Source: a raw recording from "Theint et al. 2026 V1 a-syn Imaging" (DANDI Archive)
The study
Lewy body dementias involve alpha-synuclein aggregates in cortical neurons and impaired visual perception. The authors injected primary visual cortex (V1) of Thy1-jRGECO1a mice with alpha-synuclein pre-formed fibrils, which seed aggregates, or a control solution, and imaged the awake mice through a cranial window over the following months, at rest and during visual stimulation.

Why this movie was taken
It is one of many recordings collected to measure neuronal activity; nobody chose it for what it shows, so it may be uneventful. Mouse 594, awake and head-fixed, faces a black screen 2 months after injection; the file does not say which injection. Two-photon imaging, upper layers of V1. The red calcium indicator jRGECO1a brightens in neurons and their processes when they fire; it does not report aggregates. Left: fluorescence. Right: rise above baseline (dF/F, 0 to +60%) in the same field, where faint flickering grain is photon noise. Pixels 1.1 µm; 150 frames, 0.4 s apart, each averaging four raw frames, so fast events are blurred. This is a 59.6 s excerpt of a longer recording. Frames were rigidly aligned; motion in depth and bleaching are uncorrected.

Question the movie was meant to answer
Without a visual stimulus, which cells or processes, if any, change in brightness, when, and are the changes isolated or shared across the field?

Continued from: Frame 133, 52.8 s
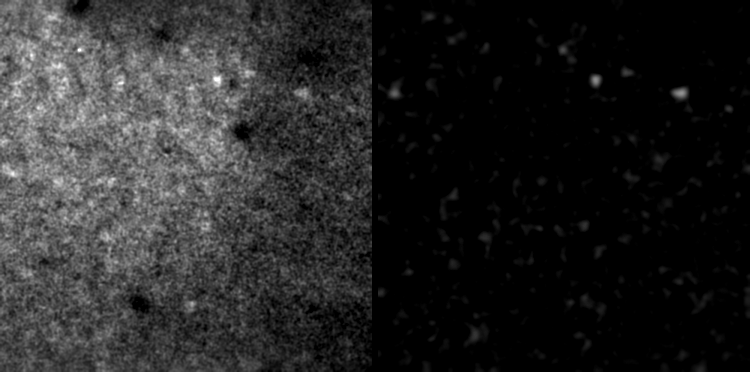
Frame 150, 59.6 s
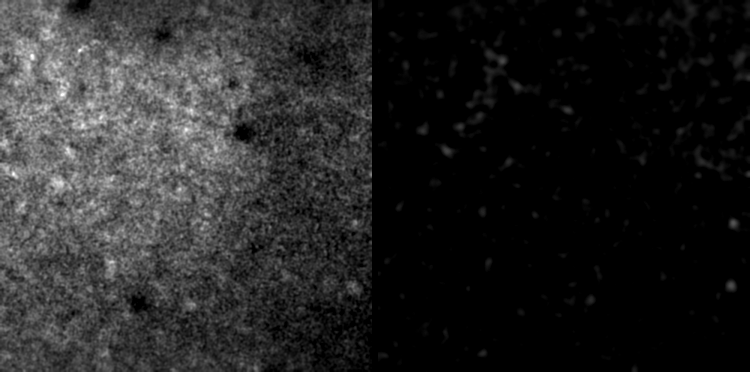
V1 ends as it began: a few neurons fire briefly and separately while the background swings. At 54.0 s one mid-field site on the brighter side gives a very strong response, and another flares below the central vessel, while neuropil is near baseline. The first is still bright at 54.4 s; both are essentially gone by 55.2 s, when a site at the dimmer edge stands out. Short bursts in single cells probably explain them.

Neuropil then sinks over about a second to its lowest level of the recording at 56.4 s, and dF/F almost vanishes everywhere. Cells and vessels keep close to their usual contrast, so defocus does not explain this; lost shared input or a uniform optical change could.

A site beside the central vessel fires at 57.2 s, where one also fired at 7.2, 14.8 and 28.8 s. Neuropil rises broadly at 58.0–58.4 s, excluding bleaching as the cause of the low phase. At 58.8 s a very strong site flares in the upper brighter region with weaker companions, and by 59.6 s only two weak dimmer-edge sites remain.

Overall, the local transients are isolated or loosely grouped, with occasional bursts of many sites. More sites are active when neuropil is raised, so part of the shared swings probably reflects firing.

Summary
V1 here is a layer of neuronal cell bodies, probably excitatory, in a mesh of dendrites and axons. It keeps firing without a visual stimulus, presumably through recurrent, thalamic and arousal-related input. Spikes admit calcium, jRGECO1a brightens, and the signal halves within 0.11–0.18 s in V1 of other Thy1-jRGECO1a mice (PMC6181368, anaesthetised), less than one frame.

Compact sites, typically 7–11 µm wide and so mostly soma-sized, flared throughout, about three per frame on average. Most were bright for one frame; those lasting longer probably kept spiking. Some fired alone (26.8 s), others in groups. The largest groups came at 7.2 s (about a dozen sites), 32.0 s (about ten) and 30.8 s; smaller ones followed at 12.0, 14.8, 37.6 and 52.0 s. Many sites fired again after quiet gaps.

Neuropil swung by up to 14% between frames: raised at 4.0, 8.0–8.8, 27.6, 34.4, 38.8 and 58.0 s, below baseline at 10.8, 33.2, 36.8, 44.8 and 56.4 s. It also declined about 9% from the first to the last ten seconds, which could be bleaching. Cells and vessels kept their contrast through the swings, so movement in depth is not a good general explanation.

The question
The movie answers this largely. Individual sites do brighten without a stimulus, mostly for one or two frames, and about 180 places did so at least once. Many fire at their own times, but active sites coincide more often than independent timing predicts, so firing is partly shared. Specific pairs of sites did not recur together more often than these bursts alone would produce.

Changes shared across the field also occur. About twice as many sites are active in raised as in low neuropil phases, which favours a real contribution from shared firing. A uniform optical change, such as in excitation light, cannot be excluded. Slight softening of fine structure at 6.8–9.2 and 28.0–30.0 s suggests small movements, but it occurs at both high and low neuropil levels. The movie says nothing about aggregates or the effect of the injection.

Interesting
1. Some sites fire repeatedly: one beside the central vessel at 7.2–8.4, 14.8, 28.8–29.6, 34.4 and 57.2 s, and one at the dimmer edge at 2.0–4.0, 40.8 and 50.8–52.4 s. They may be burst-prone or strongly driven neurons. Fairly high confidence that the places recur. Test with faster volumetric imaging, tracing each site to its soma.

2. Group bursts and neuropil need not peak together: at 7.2 and 32.0 s many sites fire while neuropil is low, and at 8.0–8.8 s neuropil reaches its maximum after the burst. The neuropil may report incoming axons as well as local cells. Low to moderate confidence. Test with a co-expressed calcium-insensitive fluorophore, a laser-power record, and pupil and running records.

3. A compact structure at the brighter edge stays bright with little dF/F for much of the movie. It could be a strongly expressing but quiet cell or process, or indicator in lysosomes, where jRGECO1a accumulates with brighter rest and smaller responses (PMC4846379); autofluorescence is another option. Low confidence. Test with LAMP1 staining and imaging in indicator-free mice.

